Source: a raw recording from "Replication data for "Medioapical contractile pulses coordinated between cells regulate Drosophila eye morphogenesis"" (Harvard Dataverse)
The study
The authors image the apical surface of the retina in intact living Drosophila pupae, through the opened pupal case, during lattice remodelling. The collection also includes laser ablations and Rho1-overexpressing eyes, and was deposited as the data behind the paper's figures.

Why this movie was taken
It is one of the unperturbed recordings, wild type apart from the reporters (inferred from the figure), with no listed stimulus. Green is Utr-GFP (F-actin), magenta is Sqh-mCherry (myosin II), and overlap is white; channel order is inferred from the file's colour tables. Each ommatidium has four central cone cells and two primary pigment cells, framed by secondary (edge) and tertiary (corner) lattice cells and bristles. Single panel; 174 frames about 4.6 s apart (file header, unconfirmed), about 13.3 min; 0.101 µm per pixel. Exact age is not given. Each time point is one plane, probably a projection of a thin apical stack, so depth is lost. Frames were binned and smoothed, with one fixed contrast per channel; overall brightness may change with bleaching or focus, and straight black borders are probably drift correction.

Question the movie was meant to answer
How, if at all, do F-actin, myosin II and apical cell shapes change over time in the unperturbed retina?

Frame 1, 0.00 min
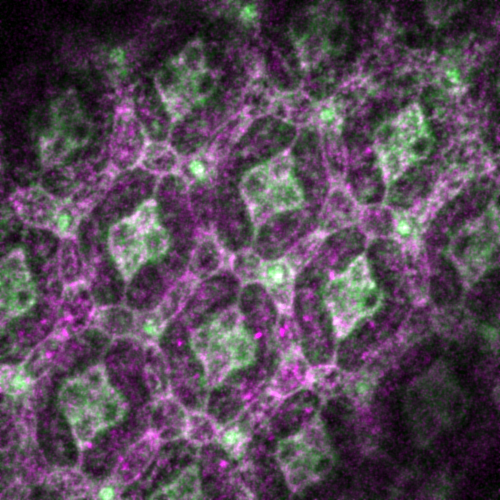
The pupal retina here is an epithelium already sorted into its repeating units but probably still adjusting cell shapes. In each ommatidium, four cone cells sit over the photoreceptors, and two primary pigment cells enclose them, meeting along short seams at the ends of the cone cluster. Secondary and tertiary lattice cells and bristle groups fill the narrow frame shared by neighbours, mostly one cell wide, which suggests that most sorting and culling of surplus lattice cells is done.

Utr-GFP is strongest across the cone-cell apices and in compact spots at the bristle groups, consistent with dense apical or bundled actin. Sqh-mCherry is enriched in the lattice, both along contacts and in a mesh across the apices, with overlapping F-actin there suggesting contractile networks. Primary cells carry sparser networks, with a few bright myosin foci. Dimmer ommatidia at the margins probably lie off the focal plane on the curved eye.

In other epithelia, medial actomyosin assembles and disassembles in pulses that shrink apices, while junctional actomyosin tensions contacts. Myosin levels already differ between lattice cells, as pulses out of phase would produce, but one frame cannot separate these from stable differences. The recording can test whether networks cycle, and whether apical area and contact length follow.

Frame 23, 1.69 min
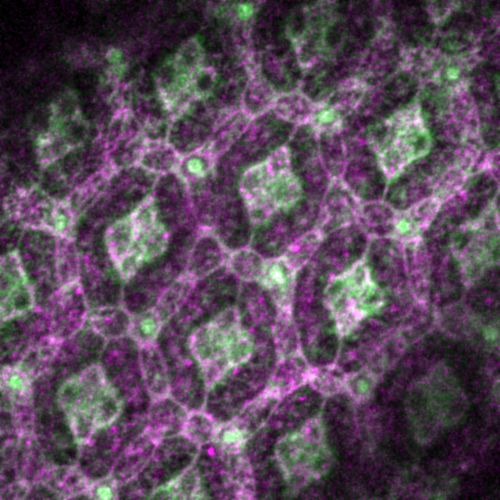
The lattice cells are remodelling their apical actomyosin within about a minute, while the cell arrangement holds. Beside the central ommatidium, the lattice cell with the densest medial Sqh-mCherry at the start loses much of it by about half a minute, partly regains it as bright foci near 1.15 min, then dims again. That favours turnover over fixed differences in myosin level, though one partial rebound does not establish a regular cycle.

Apices change size too, and not all in one direction. Beyond the small cell beside the central bristle group, a corner cell widens from a compact oval of about 8.5 µm² to about 12 µm². The small cell beside the bristle group to the right grows by about 15%, and a narrow edge cell across the ommatidium broadens, as reduced medial pulling would allow. By contrast, the corner cell near the upper bristle group narrows while myosin fills its apex, as a medial contraction would. A shared focus shift would not readily do both. The small cell beside the central bristle group becomes rounder but barely larger.

In a primary cell, one compact myosin focus beside the cone cells persists for nearly a minute, then fades, suggesting a transient assembly. I see no clear neighbour exchange, so the changes are in networks and shape, not topology.

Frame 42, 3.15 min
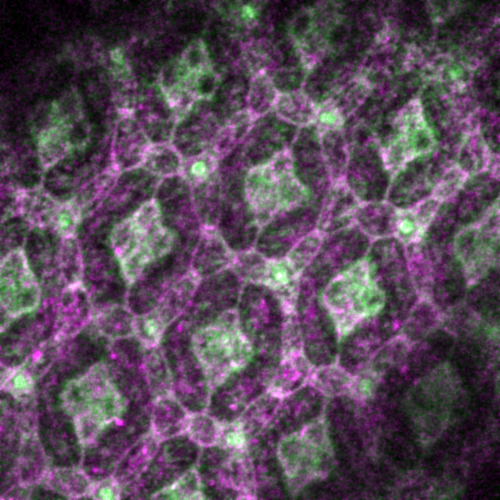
The lattice apices are changing out of step, which strengthens the case for local contraction. The myosin-rich lattice cell beside the lower central ommatidium reloads: its Sqh-mCherry is lowest near 1.9 min and returns almost to its starting level by 3.15 min, while its clear apex becomes visibly smaller. The corner cell between this ommatidium and the lower-left one narrows by about a tenth. Over the same time the small cell beside the bristle group to the right keeps widening, to about 13 µm², as its medial myosin thins. A shared focus shift would not readily produce opposite changes, so at least part of the shape change is probably real.

The edge cell beside the central bristle group loses a bright myosin focus and its interior clears, though its outlined area hardly changes. The small cells beside the central and lower bristle groups also stay about the same size. Clearing of a medial network and widening of the apex are therefore separate events, and only the second shows that a cell has relaxed.

At the cone–primary cell border of the lower central ommatidium, a myosin focus brightens at one corner, then another strengthens at the opposite corner as the first fades; both are gone by 3.15 min. These are probably brief local assemblies, but the cone cluster shows no clear matching deformation. Cell arrangement still holds.

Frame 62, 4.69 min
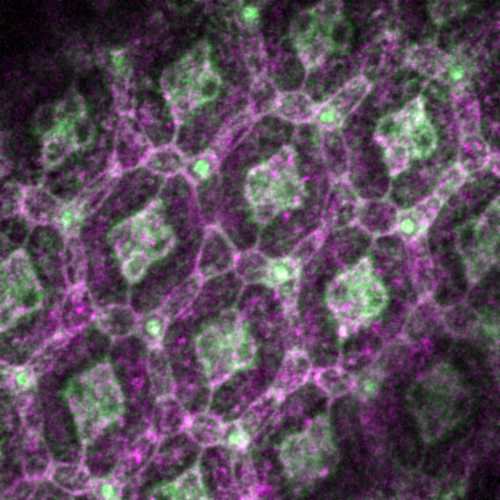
The lattice cells keep readjusting, with myosin now gathering at contacts between lattice cells as well as over their apices. The contact between the myosin-rich corner cell and the small oval cell beside it, marked earlier by one compact patch, resolves into two parallel myosin bars about 1 µm apart. Each cell has probably assembled its own bar behind the shared junction. Myosin also strengthens between the small cell of the lower bristle group and its corner neighbour, peaking near 4.5 min, and at the contact between the central bristle group's small neighbour and the corner cell beyond it.

Apices move both ways. The edge cell beside the central bristle group narrows, and the small cell beside the upper-left bristle group shrinks by about 15%. The small cells at the central and lower bristle groups each widen by more than a tenth, although the lower one still carries hazy actomyosin, so haze alone does not mean a smaller apex. The corner cell beyond the central small neighbour becomes a sharply outlined triangle but gains little area.

In the lattice cell beside the lower-left bristle, a medial myosin focus lasts from about 3.9 to 4.5 min, then disappears, suggesting local network disassembly. Neighbour arrangement still holds.

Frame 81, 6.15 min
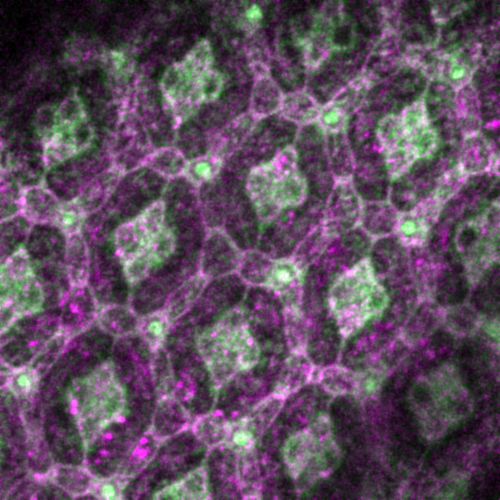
The lattice apices keep fluctuating out of step, while myosin now also gathers conspicuously in some primary cells. In the ommatidium below the central bristle group, one primary cell builds a Sqh-mCherry cluster by about 5.4 min; it becomes a ring of foci and persists at 6.15 min. Several foci also appear around the lower-left cone cluster. They carry little matching Utr-GFP, and neither cone cluster visibly deforms, so they may be myosin-rich assemblies bearing little load, or lie at a slightly different depth.

In the lattice, the small cell beside the upper-left bristle group completes a contraction of about a fifth since 3.15 min, reaching roughly 7.5 µm² soon after 5 min as F-actin fills its apex, then stays small. The corner cell to the right of the lower central ommatidium does the opposite: after a slight rise in myosin near 5 min it empties and widens. The oval cell beside it keeps its size, so neither cell visibly stretches the other. Their shared contact retains its paired myosin bars, which suggests that contact myosin can persist while the medial network turns over. Near the upper bristle group, an elongated edge cell loses its clear outline, though focus may contribute.

The triangular corner cell stays open, so the cells do not share one clock. Neighbour arrangement still holds.

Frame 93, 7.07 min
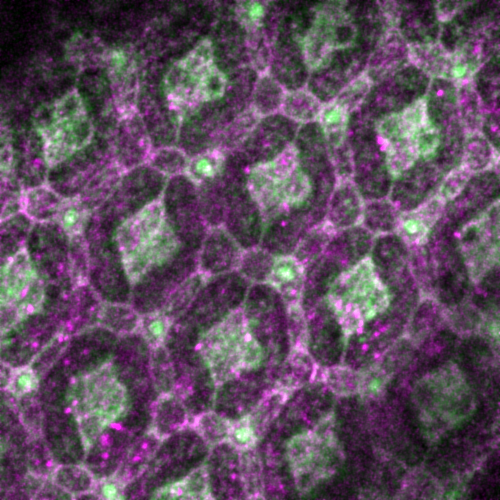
The lattice cells separate two behaviours here: one apex clears without growing, while another grows. The corner cell between the lower-left ommatidium and the one below the central bristle group becomes clear by about 6.6 min, with an actomyosin-rich rim, but its area stays near 11 µm². Its medial network has thinned while junctional actomyosin remains, although gradual change in focus may also contribute, because the margins brighten and medial signal fades in several cells. The triangular corner cell widens from about 14 to 15 µm², its largest so far, as its upper vertex broadens into a short edge. The small cell beside the upper-left bristle group stays contracted, so dwell times differ between cells.

Myosin stays strong at the contact toward the lower bristle group. The ring in the adjacent primary cell dims and loosens but is still recognisable at 7.07 min, so it has lasted about two minutes. The foci around the lower-left cone cluster also persist in similar number. Both therefore outlast many medial changes in the lattice, which fits longer-lived assemblies rather than brief pulses.

In the ommatidium right of the central bristle group, one cone cell gathers myosin foci more clearly from about 6.8 min without obvious deformation. Neighbour arrangement holds.

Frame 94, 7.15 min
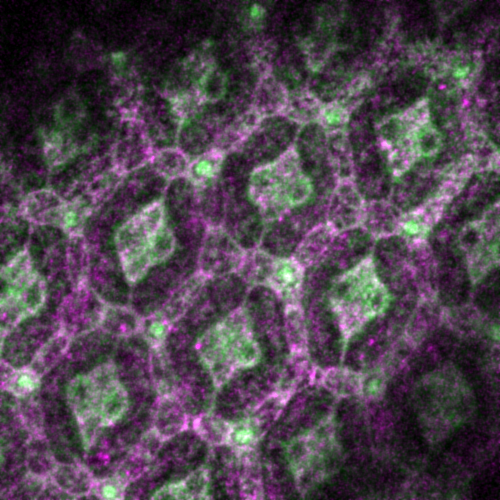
The tissue probably did little of its own here: nearly every cell type changes at once between two successive frames, far faster and more uniformly than the staggered lattice fluctuations so far. Ommatidia at the upper and lower-right margins dim together while central ones stay bright, as expected if the focal plane shifted, or was reset, across the curved eye. The labels give about five seconds, but the step alone cannot exclude a short break in recording.

The new plane still shows some structure. Several cone cells now have actomyosin-lined borders around clearer interiors, where a dense apical mesh dominated before, so mesh and borders probably lie at different depths. Most primary-cell myosin foci around the lower-left cone cluster vanish together, and those in the cone cell right of the central bristle group become much less distinct. Their loss cannot be read as disassembly, and some earlier focus disappearances may also have been partly depth effects.

Medial F-actin and myosin rise together in most lattice cells, including the recently cleared corner cell, but this is not evidence of renewed contraction: their apical areas hardly change. The triangular corner cell remains broad, strong myosin persists at the contact near the lower bristle group, now resolved as two bars, and neighbour arrangement holds.

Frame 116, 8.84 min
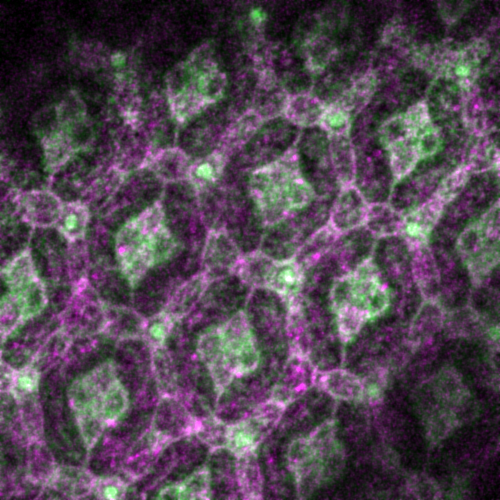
The lattice cells resume local, staggered remodelling after the focus jump, and several apices change size substantially. The corner cell near the lower bristle group widens from about 10.5 to 13.4 µm² within roughly a minute, by 8.3 min. Alongside it, the two parallel myosin bars at its contact with the small cell converge into one patch after 8.00 min. The small cell hardly changes, so the widening is not paid for by that neighbour; the contact itself may be shortening, though depth may contribute. Meanwhile the small cell beside the bristle group to the right shrinks by about a fifth, and the small cell beside the upper-left bristle group re-expands after its long contraction. The triangular corner cell also narrows, from about 15.5 to 13 µm², reversing at last.

The clearest medial surge is in the corner cell to the right of the ommatidium below the central bristle group. Its Sqh-mCherry builds into a dense cluster by 8.00 min, disperses into dimmer foci by 8.5 min, then partly re-forms by 8.84 min. Such repeated loading fits pulsed contractility, though the cell shows no simple lasting shrinkage. The adjacent oval cell becomes clearer without growing, which gives no sign that it was stretched. Paired bars persist at their contact.

A myosin focus at the edge of the lower central cone cluster persists without obvious deformation. Neighbour arrangement holds.

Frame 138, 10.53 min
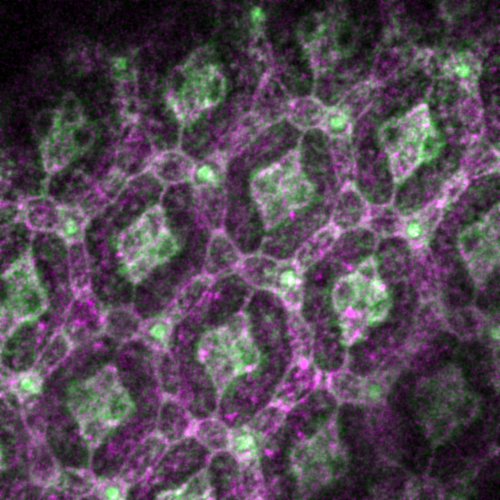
The lattice cells keep redistributing myosin between their apices and contacts. In the corner cell that surged earlier, Sqh-mCherry spreads across the apex by about 9.4 min, regathers into a compact cluster near 9.7 min, then breaks into foci. By 10.53 min much of it sits at the cell's vertices and near the contact with the oval neighbour, where two myosin bars stand slightly farther apart. This suggests repeated medial loading, with load perhaps shifting to the contacts; actual transport cannot be distinguished from local turnover. Contact myosin also peaks near 9.3 min beside the triangular corner cell, and near 10.3 min beside the small cell of the right-hand bristle group.

That right-hand small cell reaches its smallest size, about 8 µm², near 9.3 min as medial myosin strengthens, a plausible contraction. At the lower bristle group, the small cell widens from about 9.5 min, while the adjoining corner cell keeps most of its earlier expansion. The triangular corner cell becomes sharply outlined again but continues to shrink, to about 11.5 µm². Its clear look therefore comes from a thinner medial network or focus, not from reopening.

One cone cell right of the central bristle group retains its myosin-rich patch, which gathers into a few larger foci by about 10 min without obvious deformation. Neighbour arrangement holds.

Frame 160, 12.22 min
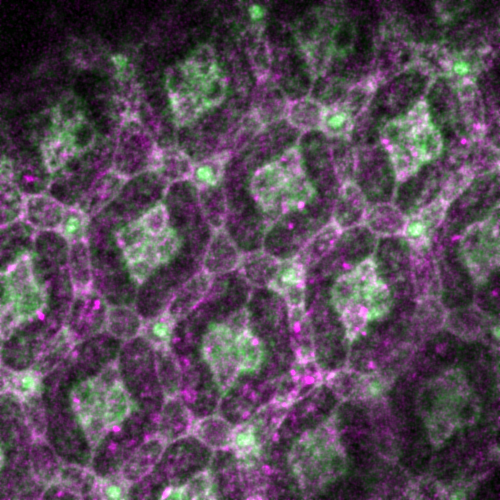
The lattice cells keep loading myosin locally, and the strongest site shifts from one apex toward the contacts and vertices around it. In the repeatedly surging corner cell, Sqh-mCherry gathers near its upper vertex by about 11.1 min and surges again near 12 min. By 12.22 min the apex looks narrower and hazier, with myosin along its long contacts and new foci in the edge cell running up to the central bristle group. This fits contraction spreading to a neighbour, though independent assembly is equally possible.

Elsewhere, the small cell beside the central bristle group widens by about a tenth and reaches its largest size yet. The small cell beside the right-hand bristle group also widens by about a tenth, whereas its corner neighbour narrows only slightly, too little to show that the pair exchanges area. The corner cell near the lower bristle group narrows from about 12 to 11 µm². The small cell beside the upper-left bristle group becomes hazier as it begins to shrink. The myosin-rich contact near the lower bristle group dims without clear loss of length, weakening the earlier shortening idea.

A primary cell of the lower central ommatidium builds a myosin patch from about 11.2 min that is still present at 12.22 min, close to where the earlier ring stood. The cone-cell cluster right of the central bristle group fades, again without obvious deformation. Neighbour arrangement holds.

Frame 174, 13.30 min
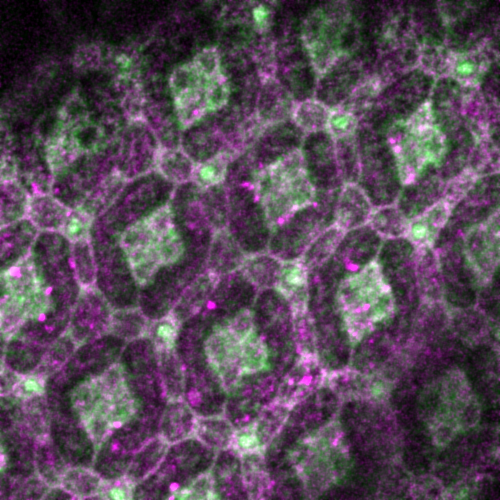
The lattice apices are still changing size at the end of the recording, without a consistent exchange between neighbours. Beside the right-hand bristle group, the small oval cell shrinks by about a tenth and becomes angular, mostly after 12.6 min. The adjoining corner cell looks rounder but gains only a few per cent, so this pair does not clearly trade area. At the lower bristle group, the small cell widens further, to almost 10 µm², and its corner neighbour also grows slightly. The small cell beside the upper-left bristle group clears without widening, and the triangular corner cell holds near 11 µm² with a slight late increase.

In the repeatedly surging corner cell and its edge neighbour, myosin weakens, leaving mainly one bright focus, so that loading was also transient. The paired bars at the contact with the oval cell become shorter and less regular.

In a primary cell right of the central bristle group, a myosin focus beside the cone cluster grows into a short bar by 12.76 min and persists without obvious cone-cell deformation. The myosin patch in the lower central ommatidium's primary cell also brightens and persists.

Over 13 minutes, medial myosin fluctuates over tens of seconds to a minute or so, while apical areas swing over minutes, some returning and others ending larger or smaller than they began. I see no neighbour exchange.

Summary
The pupal retina behaves as a stable cell mosaic whose narrow lattice keeps readjusting its shape. Lattice cells assemble actomyosin across their apices, then lose it while their contacts stay labelled. Apices often tend to be smaller when loaded with myosin, as expected if medial networks pull inward, but the relation is weak and differs between cells: some clear without widening.

Medial myosin changed within tens of seconds to a minute, and one corner cell reloaded near 3.2, 7.9, 9.7 and 12.0 min. Apical areas changed more slowly, over one to several minutes and by roughly 10–60%. The small cell beside the upper-left bristle group shrank by a fifth between about 3 and 5 min, stayed small, then re-expanded by about 9 min. A triangular corner cell grew from about 8.5 to 15 µm² by 7 min, then shrank to about 11. At some lattice contacts, myosin formed two parallel bars about 1 µm apart; one such pair lasted from about 3 min until past 12 min. Primary and cone cells gained myosin foci, but cone clusters did not visibly deform. The field-wide change at 7.15 min was probably a focus shift. I saw no clear neighbour exchange.

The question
The movie answers partly. F-actin, myosin II and lattice apical shape clearly fluctuate without a listed stimulus, locally and out of step, while the cell arrangement holds. The repeated medial loading of one corner cell, the contraction and recovery of the upper-left small cell, and the right-hand small cell's shrinkage to a minimum near 9.3 min as its myosin strengthened show this best. This supports pulsed contraction.

It does not establish a regular period: most outlined cells made only one to three large swings. Myosin did not consistently precede shrinkage, and neighbours did not consistently change in opposite directions. Some cells ended a third larger than they began, others a tenth or more smaller, but 13 minutes cannot tell net remodelling from unfinished cycles. Flattened depth, slow focus drift and the focus jump limit this, especially for medial F-actin and myosin, which rose together at the jump.

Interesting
First, primary and cone cells form compact myosin foci with little extra Utr-GFP. Some fade within a minute; others last two minutes or more, and a primary-cell patch forms twice at nearly the same place and is still present at 13.30 min. They could be weakly loaded assemblies, reporter aggregates, or actin networks Utr-GFP misses. I am confident they occur, unsure what they are. Fast z-stacks, another F-actin probe, phospho-myosin staining and Rok inhibition would help.

Second, myosin at some lattice contacts forms two parallel bars, one probably in each cell behind the shared junction. A second unperturbed eye of the same study shows the same arrangement. The bars outlast medial surges and may hold contact tension between pulses; in the fly germband, medial myosin shrinks junctions while junctional myosin stabilises them [PMC7043108]. High confidence in the bars, low in their role. A junction marker and ablation of a barred contact, compared with an unbarred one, would test it.

Third, lattice cells differ in rhythm: one corner cell reloads repeatedly while its triangular counterpart makes a single swing lasting the whole recording. Local Rho1 activity or contact tension may set the dwell time. Low confidence, from few cells. Longer recordings with a Rho1 sensor, and segmentation of many cells, could test this.

